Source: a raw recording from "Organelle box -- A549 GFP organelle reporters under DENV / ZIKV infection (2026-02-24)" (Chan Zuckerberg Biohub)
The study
Live A549 human lung adenocarcinoma cells, each well carrying one GFP-tagged organelle marker, were imaged in 3D every 6 h on a spinning-disk confocal. There were four conditions: two uninfected replicate wells, Dengue virus and Zika virus. The collection pairs organelle reporters with label-free phase. Nobody chose this recording for what it shows, so it may be uneventful.

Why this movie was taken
It is one uninfected control field, well A5, for comparison with infected wells bearing the same marker. Left: GFP-tagged RAB11A, a marker for recycling endosomes, as a maximum projection that may not span the cells' whole depth, shown with gamma 0.7; the brightest parts can saturate. Right: one plane of phase reconstructed from brightfield. There are 4 frames, at 0, 6, 12 and 18 h after the first frame; 0.352 µm per pixel. Contrast is fixed across the movies, with no added correction for bleaching, drift or focus. Cells can move, divide or detach unseen between frames. Virtual-stain predictions are not shown. No virus was added to this well, and no channel reports infection. Fields of one well may overlap and are not independent replicates.

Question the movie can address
Without virus, how do the cells and their RAB11A signal look over 18 h, and what, if anything, changes?

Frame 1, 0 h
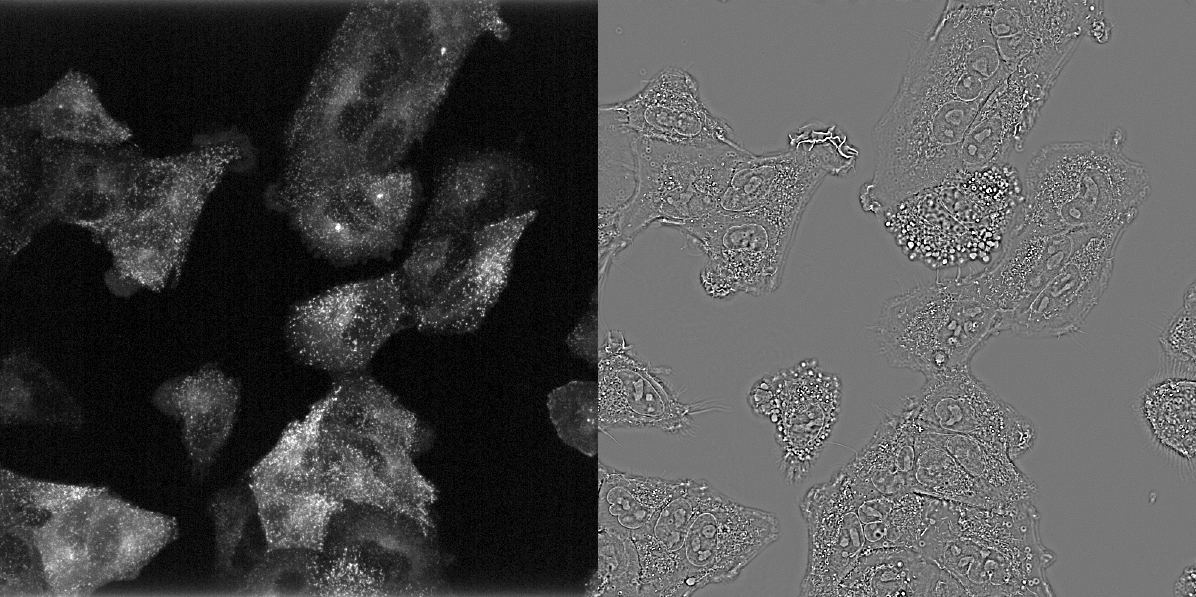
These A549 lung epithelial cells continually take up plasma membrane and its receptors and sort much of that cargo back to the surface. From other work, RAB11A in its GTP-bound form sits on recycling endosomes and recruits effectors, including FIP proteins that link it to myosin V and dynein. This balances a pool near the centrosome against carriers heading to the cell edge. With no virus added, this well tests how far that arrangement drifts through growth, movement and culture stress alone.

The cells now form spread islands with open substrate between them, and most have flat cytoplasm and distinct nuclei with nucleoli, so they look largely healthy. RAB11A marks many separate puncta throughout the cytoplasm. Some cells add a brighter patch near the nucleus, probably the pericentrosomal compartment, and others concentrate puncta along a free edge. The haze between puncta may be cytosolic RAB11A or unresolved vesicles. Signal differs severalfold between neighbours, probably reflecting unequal expression.

A few cells already stand out: one against the upper island and a small isolated one are packed with refractile granules, possibly vacuoles or lipid droplets, suggesting stress. The isolated cell keeps its RAB11A puncta, while its side bulge holds mainly diffuse signal, as though endosomes were largely excluded.

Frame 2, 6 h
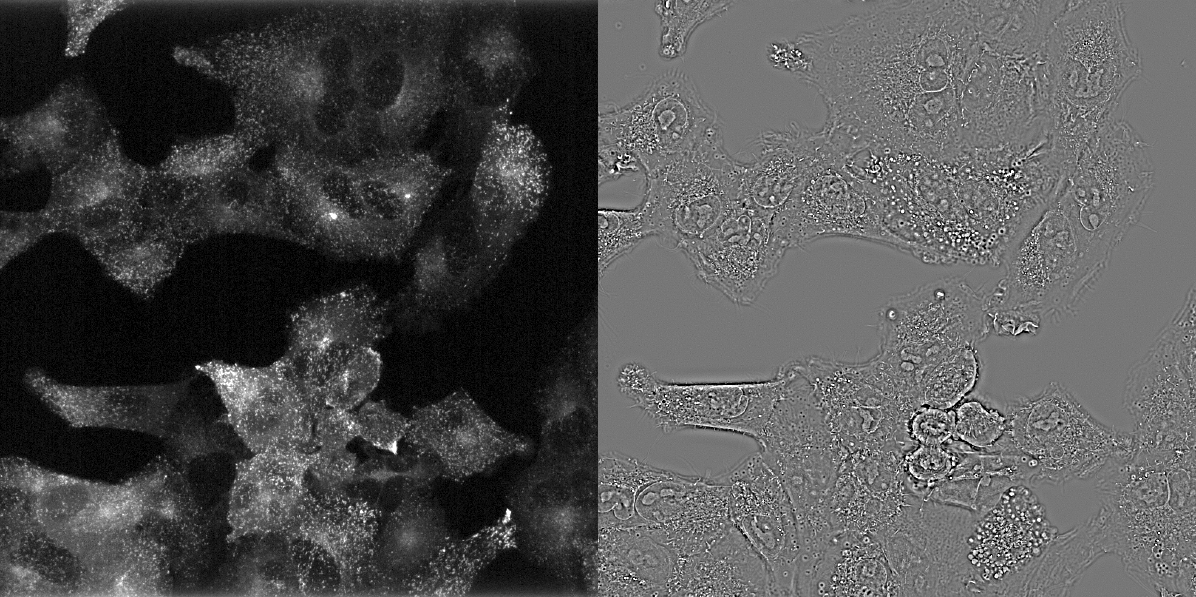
The islands are rearranging and spreading: cells crawl, remodel contacts and raise their cover of the substrate from about 58% to 76%, while recycling endosomes stay dispersed as RAB11A puncta. The left and upper groups have joined into one sheet. The central cell that bridged to the upper-right pair now adheres broadly to the island below, and its link upward has thinned to a faint, ruffled lamella with open substrate on either side.

In the lower island, three or four compact cells with thick edges have appeared. Two, each about 15 µm across, sit as a mirror-like pair meeting at a narrow waist with parallel, compact central bodies. This suggests late telophase or newly separated daughters, although chromosomes are unlabelled and no RAB11A focus is resolved at their junction. Contraction or poor attachment remains possible, especially for the others. One compact cell concentrates RAB11A along its rim and another at a pointed tip, either from carriers gathered near the membrane or from signal summed through a taller cell.

The granule-filled cell by the upper island has flattened and integrated into the sheet. It is the same cell, since it still shows two nuclei, each with a very bright RAB11A focus beside it, as if each had its own pericentrosomal pool. Its granules therefore do not mean it was dying. The isolated granule-filled cell is no longer recognisable in its old place, and a granule-packed cell with weak, mostly diffuse RAB11A now lies in the lower sheet; whether they are the same cell cannot be told.

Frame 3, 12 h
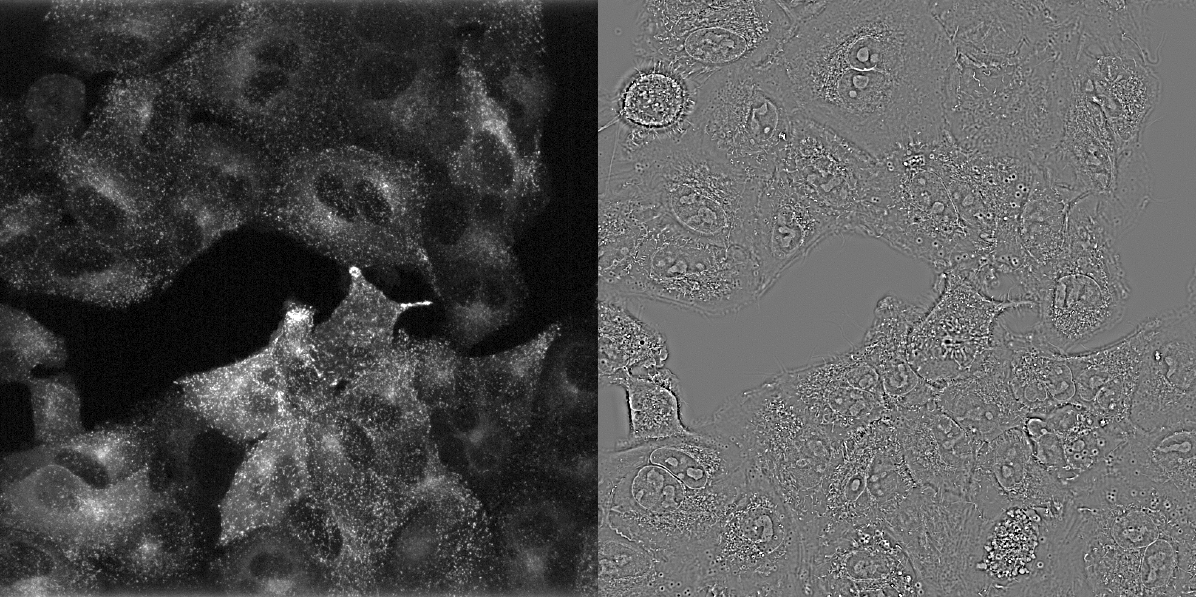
The cells are closing the open substrate by spreading and crawling, so that they cover nearly 90% of the field, and the upper and lower islands now meet at one end. Most of the compact, thick-edged cells have flattened into the lower island, which favours temporary rounding, perhaps re-spreading after division, over lasting detachment.

RAB11A puncta remain dispersed, but the island's leading cells carry intense signal in a blunt projection, a small ring-shaped tip and a thin process that reaches the other island. In migrating ovarian cancer cells, the RAB11 effector RCP recycles integrin to the leading edge, and A549 cells lacking RCP move less [PMC5739595], so local recycling may support this advance. These could equally be retracting tails or membrane folds: the tip and thin process belong to one thick-edged cell whose concave edges suggest tension.

A newly rounded cell beside the upper sheet, about 20 µm across, has dim, fairly smooth RAB11A. Fine fibres fringe it and no nucleus with nucleoli is resolved, which favours rounding for mitosis, since dividing cells keep retraction fibres [PMC7521479]; loss of adhesion is possible because chromosomes are unlabelled. In the upper sheet's binucleate cell, the two very bright foci have loosened into broader, weaker RAB11A patches still lying beside each nucleus, and its granules are much sparser. The weakly labelled granule-filled cell in the lower sheet persists and covers less area than before.

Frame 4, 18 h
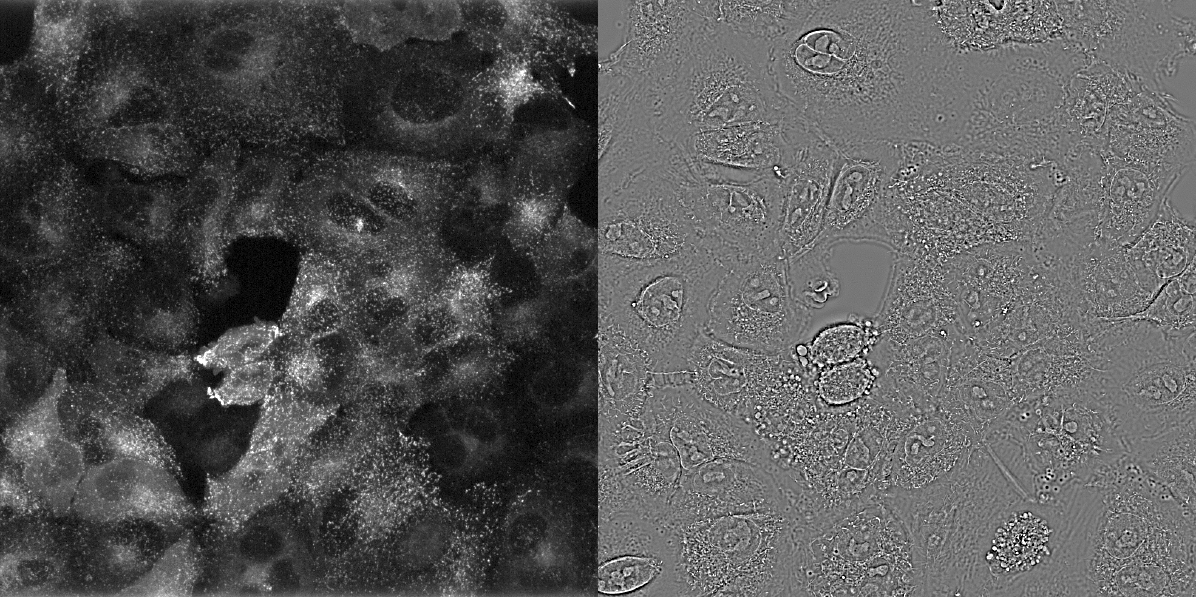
The two islands have fused into a nearly continuous sheet as cells spread and crawled across the open substrate, raising cover from about 89% to 99%. They leave one interior cell-free gap of roughly 300 µm² and slivers at the field's margin. The second dark area in the RAB11A signal is largely not a hole: phase shows granular cytoplasm there, so weakly expressing cells occupy it.

The intense leading projections are gone now that the islands have met, so they were transient; this fits either advancing protrusions or tails that retracted. Beside the gap, two adjoining compact cells with blebbed margins carry RAB11A-rich edges and tips. Their pairing suggests daughters re-spreading after division, but contraction or early damage could also produce blebs, and no mitosis was captured. Membrane folding in these taller cells may add to the bright rims.

The rounded cell by the upper sheet is no longer there. Closely apposed, narrow cells lie in the sheet nearby, so it may have divided and flattened, but it could also have detached. In the upper binucleate cell one compact, bright RAB11A focus is present again, beside or over one nucleus, so its endosome pool has probably re-clustered. The granule-filled lower cell still persists. Elsewhere RAB11A remains punctate, with perinuclear concentrations in some cells. Without virus, then, RAB11A clustering and brightness already vary with cell shape and expression.

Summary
A549 cells continually internalise membrane and receptors. From other work, RAB11A-marked recycling endosomes return much of this cargo to the surface, moving between a pericentrosomal pool and the cell edge. At 0 h, spread cells formed islands covering about 58% of the field, with dispersed RAB11A puncta, perinuclear patches in some cells and severalfold differences in signal between neighbours. By 6 h (76% cover) the left and upper groups had joined, a bridging cell had broadened onto the lower island while its upward link thinned, and compact cells had appeared there, two of them resembling newly divided daughters. By 12 h (89%) most of those had flattened, the islands met at one end, leading cells carried RAB11A-rich projections, and a cell beside the upper sheet had rounded, probably for mitosis. By 18 h (99%) the sheet had closed around one small interior gap, the projections were gone, and two blebbed, RAB11A-rich cells sat beside the gap. Spreading and migration clearly contributed to closure. Division probably did too, but no labelled mitosis was caught, and cells may have entered from outside the field. Throughout, recycling endosomes stayed mainly punctate.

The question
Partly answered. Without virus, most cells remain attached, flat and nucleated, and they convert islands into a nearly continuous sheet. RAB11A keeps its punctate and perinuclear pattern in all four frames: within cell-covered area, resolved puncta go from about 109 to 126 per 1000 µm² and median signal rises by roughly 16%, too little to separate from crowding and focus. One other field of this well and one of the second uninfected well also fill in, to 88–89%, with puncta staying near 107–122 per 1000 µm². Local changes do occur: bright edges and tips at 6 h, projections at 12 h and bright compact cells at 18 h. Rounding, blebbing, granules and RAB11A clustering therefore cannot by themselves indicate infection; one Dengue and one Zika field also show rounded and granular cells, with similar puncta densities (118–130). The 6 h gaps hide division, death and vesicle traffic, and so few fields cannot establish typical rates or show how infected cells differ.

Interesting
1. The granule-filled upper cell can be followed for 18 h because it has two nuclei. A very bright RAB11A focus sat beside each nucleus at 0 and 6 h; these loosened into weaker juxtanuclear patches at 12 h, and one compact focus was present at 18 h, while the large granules cleared. The pool may disperse and re-cluster around centrosomes, although aggregates of tagged protein or a focus missed by the projection remain possible. Full-depth imaging every few minutes with a centrosome marker and transferrin uptake would test this.

2. A granule-filled cell in the lower sheet moves only about 5 µm from 6 to 18 h, and its granular area shrinks by about a third, from roughly 540 to 350 µm², while its neighbours remain spread. It may be a vacuolated, lipid-loaded or dying cell, possibly lying on top of the sheet; confidence is moderate. Lipid, lysosome and caspase dyes with 3D imaging would distinguish these.

3. A large, flat upper-sheet cell seems to hold two or three closely apposed nuclei beside one shared RAB11A patch in all four frames, so if cytokinesis failed, or cells fused, it happened before filming. Depleting RAB11 disrupts abscission in HeLa cells [PMC12395799], but nothing here ties these nuclei to the tagged RAB11A; confidence in a cause is low. DNA and membrane labels, compared with untagged cells, would test this.

